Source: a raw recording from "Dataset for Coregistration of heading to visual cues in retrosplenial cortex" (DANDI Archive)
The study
The authors ask how mouse retrosplenial cortex relates the sense of heading to visual landmarks. Awake mice are head-fixed under a two-photon microscope in an air-floated circular chamber with visual cues on its wall; a motor turns the chamber, so heading relative to the cues changes while the head stays still. Local neurons or incoming axons are imaged.

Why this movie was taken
It is one of many recordings made to compare activity with heading; nobody chose it for what it shows. Female mouse SKKS103 (Slc17a7-Cre); identical cues on opposite walls; lighting not recorded. The single grey panel shows axons and boutons from higher visual areas AM/PM in retrosplenial cortex, labelled with GCaMP7b (brighter when an axon is active; one file field says GCaMP6s). Chamber still 0-3.8 s, turning 3.9-22.7 s (about 19 degrees/s), still 22.8-33.3 s (heading about 88 degrees), turning 33.4-53.7 s (about 18 degrees/s, though heading advances only about 11 degrees between 46 and 48 s). Back at starting heading at 33.7 s. 180 frames, 0.3 s apart, each averaging three raw frames; 1.09 µm pixels, field about 414 µm. Lightly smoothed, fixed contrast; motion and bleaching uncorrected; orientation may be rotated or mirrored.

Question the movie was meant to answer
Does the fluorescence of these axons and boutons vary with chamber movement or heading, and if so, where and when?

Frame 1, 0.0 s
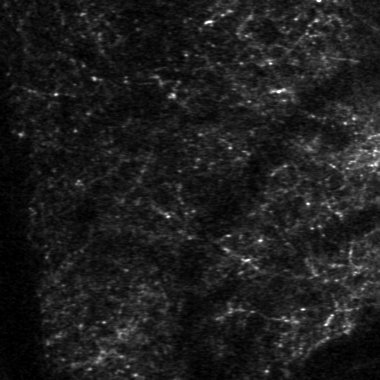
Long-range axons from excitatory neurons in visual areas AM and PM run through retrosplenial cortex here; their cell bodies lie elsewhere, so the fluorescence reports what these visual areas send in. Each axon carries boutons, presynaptic swellings where an arriving spike opens voltage-gated calcium channels. Calcium triggers transmitter release, probably glutamate given the Slc17a7-Cre line, and also binds GCaMP, which brightens within a fraction of a second and decays more slowly. Retrosplenial neurons could combine this visual input with head-direction and self-motion signals to anchor heading to landmarks. Turning the chamber sweeps the cues past a mouse whose head stays fixed, so visual motion changes without head rotation. Because opposite walls carry identical cues, a purely visual axon could respond similarly at headings 180 degrees apart.

The chamber is still now. Thin fibres with beaded bright points, probably boutons, cross the field, including a strongly fluorescent short segment in the close-up and a dense plexus at its margin. Darker bands and gaps lack labelled axons and are probably blood vessels and unlabelled cell bodies. One frame cannot separate recent spiking from high indicator expression or resting fluorescence, which is substantial in GCaMP7b; only changes over time will show which axons are active.

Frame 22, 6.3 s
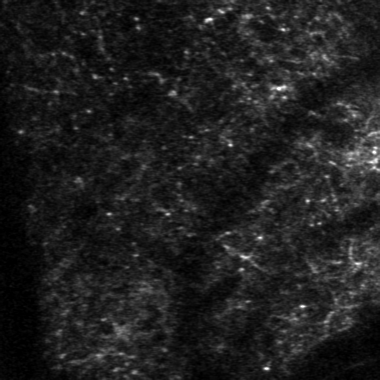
One axon, the short beaded fibre at the lower-left corner of the close-up, probably fires twice while the chamber is still. Its shaft and boutons brighten within 0.3 s of the start, fade by 1.8 s, rise again at 3.0-3.3 s and then fade through 5.4 and 6.3 s as calcium clears and GCaMP unbinds. A bouton about 200 µm away brightens and fades with it both times, so it probably sits on another branch of the same axon; a focus change would not pick out these two places. Both rises precede the turn at 3.9 s, so spontaneous firing, arousal or the stationary view could have driven them.

The AM/PM projection also shows a common signal. Diffuse fluorescence across the labelled tissue rises about 12% at 0.9-1.2 s, subsides, then rises about 14% between 4.2 and 5.1 s, just after the turn begins and before the brain moves appreciably. Many axons too fine to resolve could be taking up calcium together, from visual motion or arousal; the earlier rise shows that turning is not required. A fibre below the bursting axon, beyond the dark gap, dims meanwhile, perhaps the tail of earlier activity. By 6.3 s, about 30 degrees into the turn, the tissue has shifted and fine fibres look softer.

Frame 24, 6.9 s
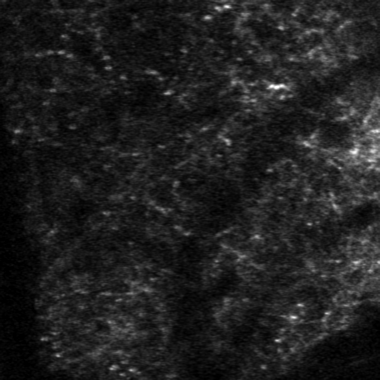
The brain probably moved relative to the imaging plane, so this interval gives no clear evidence that the turn, now near 42 degrees, changed what individual AM/PM axons send. Between 6.3 and 6.9 s, boutons and fibres across the whole field shift by up to a few micrometres. Several bright ones fade together, including the oblique axon beside the dark gap and an isolated bouton near the lower margin, while a beaded row and other clusters sharpen elsewhere. Boutons are only about a micrometre wide, so slight axial movement would swap which ones are in view. Coordinated firing would more likely change brightness along fibres that stay in place, and GCaMP7b usually decays more slowly than these losses. In awake head-fixed mice, stepping or postural effort commonly moves the brain this way, though the mouse's behaviour is not visible here.

The strongly fluorescent short segment stays bright but changes shape, so any extra calcium there cannot be separated from the movement.

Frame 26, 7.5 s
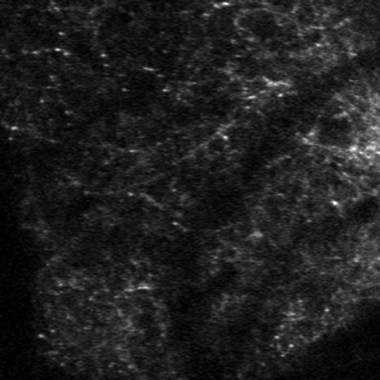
The brain is probably still moving through the imaging plane, so AM/PM axons again show no separable response to the turn, now near 54 degrees. Boutons across the field shift together by about 3-4 µm between 6.9 and 7.5 s, while fibre identity changes on both sides of the dark gap. By 7.2 s a long oblique axon beside that gap becomes traceable, and it is clearer at 7.5 s. Meanwhile the bouton cluster near the lower margin survives at 7.2 s and is largely gone at 7.5 s.

The strongly fluorescent short segment goes from a flat beaded row to a dimmer, forked outline, suggesting that neighbouring stretches of axon are entering the plane. Firing would not redraw an axon's course. A bouton at the edge of the lateral dark cleft and a short fibre in the lower plexus stand out more at 7.5 s; either could have fired, but each could equally have come into focus.

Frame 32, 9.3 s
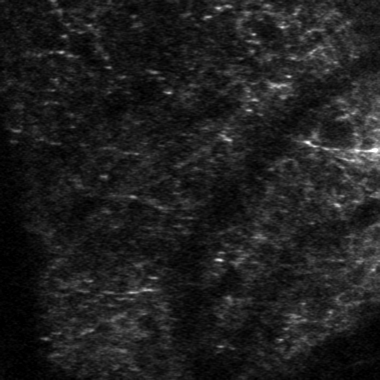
AM/PM axons still show no clear common response as the turn passes from about 54 to 90 degrees; brain movement probably dominates again. Most fibres lose definition at 7.8 s, partly recover by 8.4 s, then are replaced by others. The oblique axon beside the dark gap fades, reappears at 8.7 s and is mostly lost by 9.3 s, when the forked segment is a flat row again. This back-and-forth supports the earlier focus explanation: GCaMP7b signals should not switch repeatedly like this within a few hundred milliseconds.

The best candidate for firing is the axon under the round dark area, probably an unlabelled cell body, beside the dense plexus. Its shaft is brighter and more continuous at 9.3 s than at 7.5 s, but it also came and went between, so it may simply lie better in plane. A bouton pair bordering the lower dark gap brightens from 8.7 s, with the same ambiguity. Boutons stretched alike across the field at 9.0 and 9.3 s reflect movement, not swelling.

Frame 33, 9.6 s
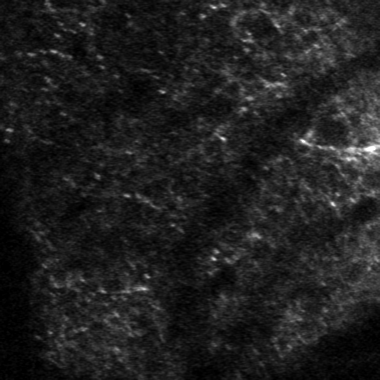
AM/PM axons still show no separable response as the turn reaches about 96 degrees; the brain probably slid sideways and then slowed. Boutons and fibres on both sides of the dark gap are displaced together by about 6 µm in 0.3 s, far faster than axons could remodel. Boutons that were stretched at 9.3 s are compact again, which supports the earlier reading that movement had smeared them.

The axon under the round unlabelled area stays bright through this shift, with its brightest stretch beside the plexus now broader. Sustained calcium would look like this, but so would a strongly labelled axon remaining in plane, and the finer fibre beneath it has become patchy, suggesting that depth changed too. The bouton pair bordering the lower dark gap now appears as two dimmer, more distinct points, so its candidate rise was not sustained. Fibres curving around another probable cell body have also become clearer, more likely through focus than firing.

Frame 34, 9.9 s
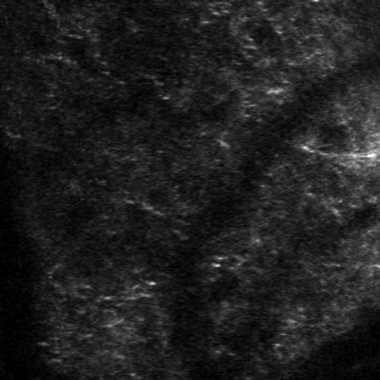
AM/PM axons again show no separable response as the turn reaches about 102 degrees. The brain is probably moving once more, so the slowing I inferred at 9.6 s was only brief. Boutons and fibres on both sides of the dark gap shift together by about 8 µm, and compact boutons become short parallel streaks, as expected when tissue moves while each frame is being collected.

The axon under the round unlabelled area keeps its course but looks thinner and dimmer, and the beads beneath its brightest stretch nearly disappear. This weakens the case for sustained firing, though smearing and a depth change could also hide calcium that is still raised. An isolated bouton across the gap fades at the same time, and the fibres curving around the other probable cell body lose their outline. A few boutons near the lower dark gap stay bright, so the dimming is uneven, which fits axons tilting through the plane better than a shared fall in firing.

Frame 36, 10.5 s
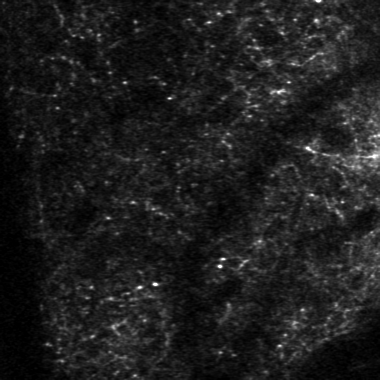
The brain probably comes nearly to rest, so AM/PM axons can be followed better as the turn reaches about 114 degrees, but they show no common rise. Boutons streaked at 9.9 s are compact by 10.2 s, and those on both sides of the dark gap then hold position to within about a micrometre until 10.5 s. The bright pair bordering the lower gap and the row across from it regain contrast together, which fits unsmeared resting fluorescence better than simultaneous firing. Much of the dimming at 9.9 s was therefore probably smearing, more than the tilting I favoured.

The best firing candidate is now an oblique axon across the gap from the round unlabelled area: separate beads at 10.2 s become a brighter, continuous shaft at 10.5 s with little sideways shift. Calcium entry could do this, but a small depth change remains possible, since thin fibres at the lateral margin also emerge. The axon under the round area keeps its bright end while its middle thins, so it gives no sign of a new burst.

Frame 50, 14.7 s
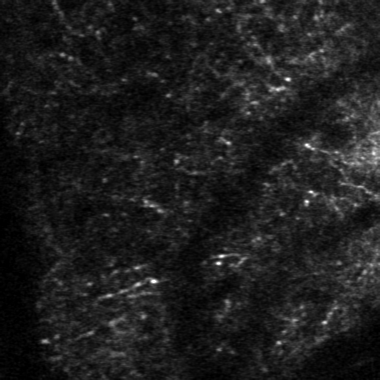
Individual AM/PM axons now probably become active, giving the clearest separable changes of the turn so far. The brain stays within about a micrometre from 10.5 to 13.2 s, so focus is a weaker explanation there. A bouton between the two dark gaps, faint at 11.1 s, is bright by 12.0 s (about 144 degrees) while its neighbour barely changes, and a beaded axon near the lower margin brightens almost together with it, at 11.7-12.3 s. Both remain bright past 14 s, dipping only when the image softens, so either firing is sustained or a slight depth change exposed them. Another fibre, beside the dense plexus, strengthens by 13.2 s and forms a continuous bright shaft at 13.8-14.1 s (about 184 degrees). The brain jumps by about 3 µm at 13.5 s and back by 14.1 s, yet this fibre stays bright after the return, which favours calcium entry.

These onsets could reflect cues crossing different receptive fields, but one pass cannot separate heading from visual motion, arousal or spontaneous firing. By 14.7 s fine boutons soften field-wide while parallel fibres emerge across the lower gap, so the plane has probably shifted again.

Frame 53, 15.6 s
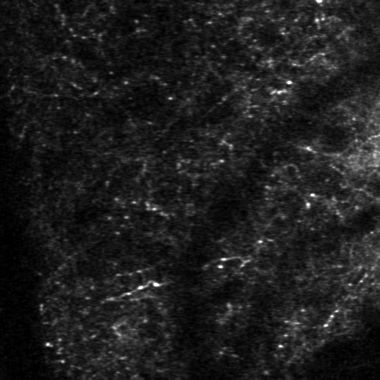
The axon beside the dense plexus, my candidate for firing at 14.1 s, is probably clearing its calcium. Its continuous shaft fades stepwise from 14.4 s and is only a faint trace by 15.6 s, while a bouton pair nearby stays bright. GCaMP unbinding after a brief burst could produce this decline, but focus may contribute: the axon under the round unlabelled area takes a flatter course by 15.6 s, so the local plane is changing.

Elsewhere, AM/PM axons still show no common response as the turn passes from about 196 to 213 degrees. Boutons drift together by about 4 µm, and fine ones soften at 15.3 s, then sharpen across the field at 15.6 s as a thin oblique axon appears between the two plexus-poor regions, which fits movement better than synchronous firing. The bouton between the dark gaps that brightened near 12 s remains bright, suggesting continued activity or simply good focus. A bouton just beyond it strengthens only at 15.6 s, too briefly to call firing.

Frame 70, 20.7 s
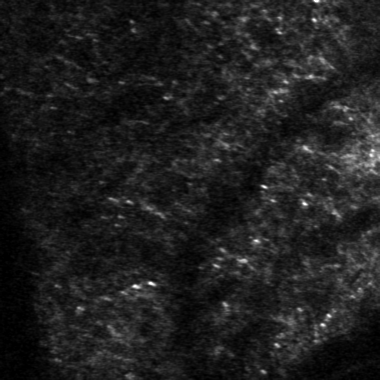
Two AM/PM axons are the best candidates for firing late in this turn. Between 19.2 and 19.8 s, as the turn nears 295 degrees (heading about 29 degrees), a beaded fibre arching over the round unlabelled area and a short oblique segment across the dark gap brighten more than threefold. The axon under the round area and the bright bouton across the gap stay in place and change less, so calcium entry is plausible. However, the brain moved about 2 µm at 18.9 s and fine boutons across the field sharpen at 19.8 s, so a changed focal plane may contribute.

By 20.7 s both candidates are weaker but traceable. Calcium clearance could explain this, but fibres and boutons have shifted together by about 4 µm and stretched into parallel streaks, so movement alone could cause much of the fading. The diffuse signal of the AM/PM projection also rises, by about 12% from 18.6 to 20.4 s, well after the turn began. A burst of arousal or effort could raise both activity and brain movement, but the simultaneous plane change leaves this unresolved. One pass cannot establish heading preference.

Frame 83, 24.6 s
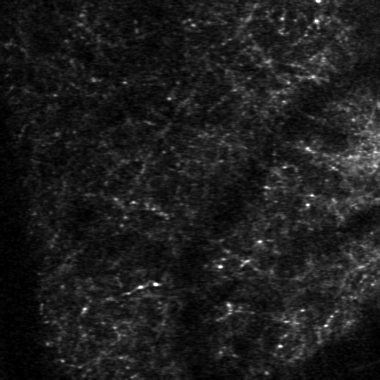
The brain probably settles, so AM/PM axons can be compared across the end of the turn. Their diffuse fluorescence falls about 8% from 20.4 to 22.5 s and is then nearly flat, so most of the fall precedes the stop near 22.8 s and no separate drop marks it. Streaked boutons are compact by 21.3 s, and landmark boutons then nearly hold position. The beaded axon beside the lower dark gap stays bright throughout, its fine shaft linking two strong boutons.

The oblique beaded axon that burst before the first turn gives a small brief rise at 21.6-21.9 s, and its distant partner bouton rises with it, so this is probably a weaker burst during turning. The fibre arching over the round unlabelled area is still clear at 21.3 s, weakens by 21.9 s and is nearly lost by 24.6 s. This decline amid sharp neighbours supports calcium clearance after firing. A long oblique axon near the lower margin is visible at 21.3-21.9 s and fades by 23.4 s, perhaps after a late burst. Slow depth drift remains possible, since fibres emerge along the lateral plexus by 23.4-24.6 s. The chamber has made nearly one revolution, so its heading is close to where it began.

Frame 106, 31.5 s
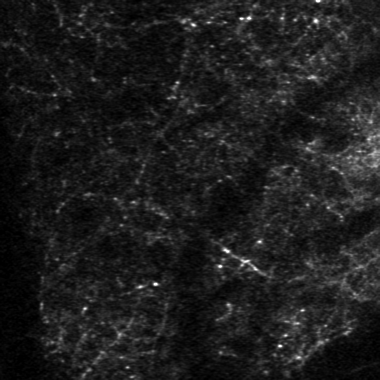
One AM/PM axon probably fires twice while the chamber stands still, so neither chamber motion nor a change in heading is needed to activate this input. It is the same oblique beaded axon beside the central dark gap that burst before the first turn. Mostly faint at 24.6 s, it brightens along its shaft and boutons within one frame at 24.9 s, fades stepwise through 27.0-29.1 s, remains dim at 30.3 s and rises again at 30.6-31.2 s. The bouton about 200 µm away follows both bursts, supporting the idea that it lies on the same axon. Most other boutons do not change, and the diffuse signal of the projection stays flat, so these events are private to this axon and cannot be focus. The first decline probably reflects calcium clearance and GCaMP unbinding after the spikes stop. Spontaneous firing, arousal or the stationary view could drive it; the heading here, about 88 degrees, is within a few degrees of that during its earlier bursts.

Slower changes probably reflect depth drift: the bouton pair beyond the gap gradually dims as a neighbouring fibre emerges, and fibres surrounding an unlabelled area become clearer. A long thin axon, best traced at 31.5 s, could have fired or entered the plane.

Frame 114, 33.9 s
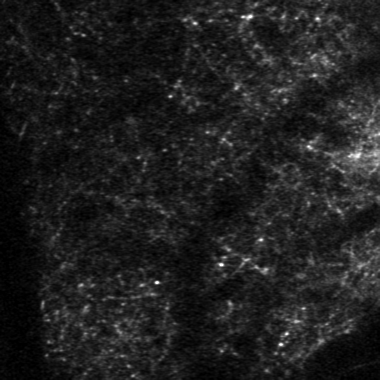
The oblique AM/PM axon beside the central dark gap is probably clearing calcium from its second burst of this still period. Its shaft dims progressively from 31.8 to 33.0 s while most boutons hold position, so the decline is well under way, though not complete, before the chamber restarts at 33.4 s.

Once turning resumes, the AM/PM projection brightens broadly: diffuse fluorescence climbs about 5% in the frame that spans the start and about 11% by 33.9 s, whereas it had varied by only 1-2% during the still period. The first step comes before any measurable shift, so it is not simply movement. Visual motion could activate many axons at once, but arousal or the mouse's own stepping could do the same. From 33.6 s the brain also shifts by 1-2 µm and changes depth: a fibre crossing the dimmed axon becomes clearer, another emerges below the bouton pair across the gap, and the arc around an unlabelled area fades. A patch of the dense lateral plexus brightens at 33.6 s and more compactly at 33.9 s, where activity and focus cannot be separated. Heading has just returned to its starting value, so heading alone is a weak explanation.

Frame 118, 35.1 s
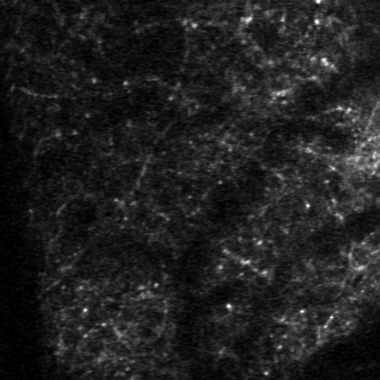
The broad brightening of the AM/PM projection continues early in the second turn. Diffuse fluorescence stands about 11-15% above its level in the still period at 34.2-35.1 s, as it would if many unresolved axons were more active; visual motion, arousal or self-motion could each drive this, and a changing focal plane may add to it. A few axons also stand out. Compact boutons on both sides of the central dark gap move by only 1-2 µm from 33.9 to 34.8 s, so changes in this stretch are easier to trust. An isolated bouton below the plexus, barely visible at 33.9 s, is bright at 34.2 s and still bright at 35.1 s, despite dipping between. A short fibre across the nearby plexus-poor region also brightens at 34.2 s and stays raised. Calcium entry could explain both.

Between 34.8 and 35.1 s, about 30 degrees into this turn, the brain probably shifts depth abruptly. A long oblique axon and fibres curving around unlabelled areas emerge together, while boutons that had marked position dim or vanish. The plexus's compact bright spot, stable until then, is lost at the same moment, so its disappearance does not show that firing stopped.

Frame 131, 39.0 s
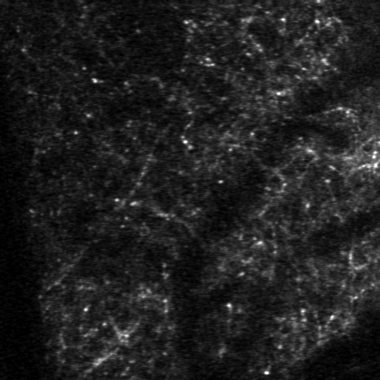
The AM/PM projection stays broadly bright as the second turn passes from about 30 to 110 degrees, with diffuse fluorescence about 14-20% above its level in the still period. Many unresolved axons probably remain more active, though the abrupt depth change at 35.1 s may have brought denser labelling into the plane. Against this background, a long oblique axon near the lower margin is the best single candidate for firing: it emerges at 36.6 s, brightens along its shaft to 38.1 s, then partly fades by 39.0 s, while isolated boutons hold position to within a micrometre or two.

A short beaded axon bordering the central plexus-poor region is harder to interpret. Absent at 35.1-35.7 s, it emerges at 36.0-36.3 s, is strongly bright by 36.6 s and is unchanged at 39.0 s. Sustained spiking could do this, but it appears just as fibres soften across the field and then regain definition in a slightly different plane, so exposure by depth movement is at least as likely. The beaded arc beside the lateral plexus is redrawn at the same time. Visual motion, arousal and spontaneous firing all remain possible causes of the activity.

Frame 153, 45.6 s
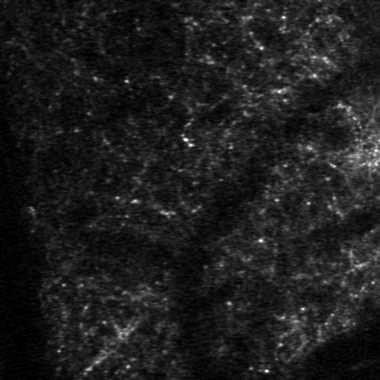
The broad brightening of the AM/PM projection subsides as the second turn passes from about 110 to 237 degrees. Diffuse fluorescence falls in steps from about 20% above its still level at 39.3 s to about 12% at 41 s and 4-6% by 45.3-45.6 s, although turning continues at about the same rate. Activity that adapts to continued visual motion, or waning arousal, would do this; slow depth drift probably contributes. The strong bouton pair in mid-field holds position to within about 3 µm. Meanwhile, fibres beside the central dark gap fade by 42.3-43.5 s, and the lateral plexus changes from a few sharp boutons to a broader patch of fine beads. The arc over the round unlabelled area loses its long shaft, and beads become traceable down its side. Different stretches of axon entering the plane would do this.

A thin oblique axon fades from 39.0 s, is partly traceable at 41.1 s and weaker by 42.3 s, perhaps clearing calcium. A straight lower lateral fibre stands out only at 45.6 s, too briefly to call firing. The lower-margin axon is clear again at 40.2 s, weaker by 43.5 s and clear at 44.1-45.6 s, which fits repeated firing or shifting focus better than one brief burst.

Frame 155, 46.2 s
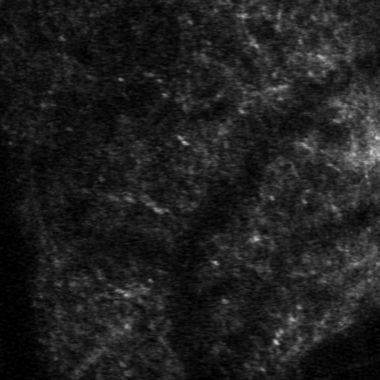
The brain probably jolts and changes depth as the second turn reaches about 240-245 degrees, so AM/PM axons give no readable response here. At 45.9 s boutons on both sides of the central dark gap are drawn into parallel oblique streaks. By 46.2 s many are more compact, a few micrometres from where they were, but the tissue has not returned to the same plane. The beaded arc over the round unlabelled area breaks into diffuse patches, the lateral plexus loses its separate boutons, and the lower-margin axon becomes a faint band. Losses this widespread within 0.6 s fit defocus better than many axons falling silent together.

A few boutons near the lower lateral edge stand out at 46.2 s, but could simply have entered focus. The jolt comes close to when heading advance slows, around 46 s; a struggling or bracing mouse could perhaps explain both, though its behaviour is not visible. Any neural effect of that slowing must be judged after the tissue settles.

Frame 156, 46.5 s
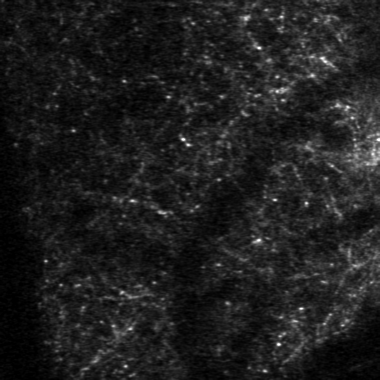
The brain probably settles back near its imaging plane, so AM/PM axons become readable again without evidence of a new common response. Within 0.3 s, fine boutons sharpen on both sides of the central dark gap, and most landmarks shift together by only about 4 µm. The strong mid-field streak resolves into two boutons, and separate beads reappear around the round unlabelled area and in the lateral plexus. An oblique axon above that area looks brighter and more continuous, but it was already a blurred band at 46.2 s, so refocusing explains it more simply than firing.

This rapid recovery of familiar fibres supports the view that the axons had not fallen silent. It also suggests that the loss at 46.2 s was a brief excursion with movement blur, rather than a lasting depth change. Heading advance has only just slowed, so any neural effect still needs later, steady frames.

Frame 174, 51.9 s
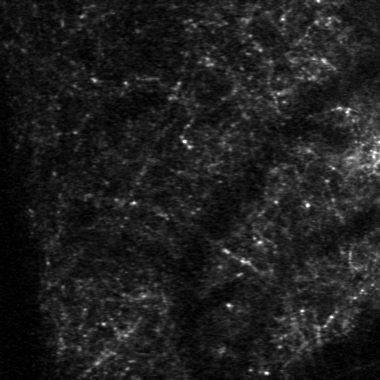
The oblique AM/PM axon below the central dark gap, the one that burst while the chamber was still, probably fires again as the second turn goes from about 247 to 331 degrees. Faint from 46.5 to 48.0 s, its shaft and boutons brighten almost fourfold within one frame at 48.3 s, then fade through 49.2-50.7 s. The brain shifts by less than half a micrometre at the onset, most other boutons do not change, and the partner bouton about 200 µm away rises in the same frame, so calcium entry is the strong explanation. A weaker rise peaks at 51.9 s and the partner bouton shows it too, although the plane shifts at 50.4-51.0 s, when a fibre and a bouton near the lower margin come and go. The burst therefore occurs at headings near -11 and, more weakly, 59 degrees, as well as near 90 degrees when still, so one preferred heading would not explain it.

The first burst comes as normal heading advance returns at about 48 s, perhaps by chance. Diffuse AM/PM fluorescence is near its still level at 47.7-49.2 s and 8-10% higher at 51.0-51.9 s. Resumed visual motion could contribute, but the earlier decline began before the slowing, and the plane change adds doubt. The arc over the round unlabelled area and a thin row across the field stand out at 51.9 s, too late to judge.

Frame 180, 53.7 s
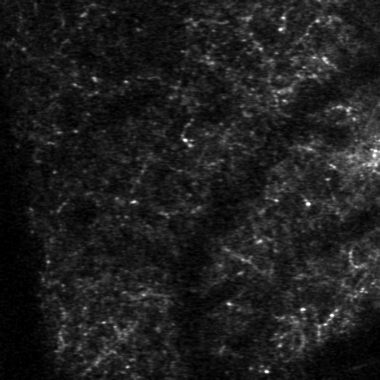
The oblique AM/PM axon below the central dark gap probably stops firing and clears its calcium as the second turn goes from about 331 degrees to a full revolution, with the chamber still turning at the end. Its shaft and two strong boutons dim stepwise from 52.2 s and are faint by 53.7 s, still along the same course. The partner bouton about 200 µm away dims in parallel, while the bright isolated bouton across from the axon loses much less, so this decline supports a second burst. Slow depth drift may contribute, since a small bouton beside the axon dims too while fibres curving around unlabelled areas in the lower lateral plexus become clearer.

The thin row, which stood out at 51.9 s, also weakens, through brief firing or drift; the arc over the round unlabelled area dims only slightly. Diffuse AM/PM fluorescence eases from about 12% to 8% above its still level, so there is little common change. Across the recording, two signals are clear: individual axons firing at different times, including while the chamber was still, and a broad brightening at both turn onsets. With this much brain movement and so few passes, heading tuning remains unproven.

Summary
Excitatory axons from AM/PM carry visual signals into retrosplenial cortex, where local neurons may combine them with heading and self-motion signals. Spikes let calcium into the boutons, GCaMP brightens, and its fluorescence falls as calcium clears.

The projection behaves in two ways. As a whole, its diffuse fluorescence rises about 12% at 0.9-1.2 s while the chamber is still, about 14% within a second of the first turn and up to 20% in the second turn, starting at 33.3 s. It subsides during each turn and is steady to 1-2% from 23 to 33 s.

Single axons also act on their own. One oblique beaded axon probably bursts at 0.3, 3.0, 24.9 and 30.6-31.2 s with the chamber still, weakly at 21.6 s, and at 48.3 and 51.9 s while turning. A bouton about 200 µm away follows every burst, so it is probably on the same axon. Other axons brighten at 11.7-14.1 and 19.2-19.8 s. The brain repeatedly moves through the imaging plane (6.3-10.2, 35.1, 45.9-46.2 and 51.0 s), which makes many other changes ambiguous.

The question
In part, yes. The broad signal rises at both turn onsets (3.9 and 33.4 s), before the brain shifts appreciably. The unlabelled margins do not brighten equally, which argues against stray light. Yet a similar rise occurs before any turn, and no separate drop marks the stop at 22.8 s. Turning is therefore not necessary, and arousal or stepping could be the driver rather than visual motion. In this dataset, three of four other AM/PM recordings also brighten at turn onset, by about 15-60%, but one does not, and axons from the anterodorsal thalamus brighten too, so the effect is neither universal nor special to visual input.

Single-axon firing is best seen at 24.9-33.0 s while still and at 48.3 s while turning. Heading tuning is not established. The oblique axon's four bursts at rest came at headings of 88-94 degrees, but it also fired near -11 and, more weakly, near 59-66 degrees, and it was quiet through most of both turns. Two turns with changing depth cannot test whether responses repeat, at the same heading or 180 degrees apart.

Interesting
1. One axon burst four times at rest and seldom while turning. The parked view, which was almost the same in both still periods, or a quiet state could favour it. I am confident of the calcium signal, because a bouton 200 µm away follows it while most others do not change, but not of the cause. Parking the chamber at many headings, in light and darkness, would test it.

2. The whole projection brightened at turn onset. In other visual axons, those from the retina, activity depends on running speed and pupil size as well as vision (PMC7427318), so arousal is a serious alternative to visual motion. I am fairly confident of the rise but not of its cause, and a small depth change could add to it. Recording pupil and running during turns in darkness, with a calcium-insensitive second label, would separate these.

3. The short beaded axon that appeared at 36.0-36.6 s is still bright at 53.7 s. It emerged just as the plane changed and then stayed at the contrast ceiling, so depth drift is at least as likely as persistent firing. Volumetric imaging would decide.

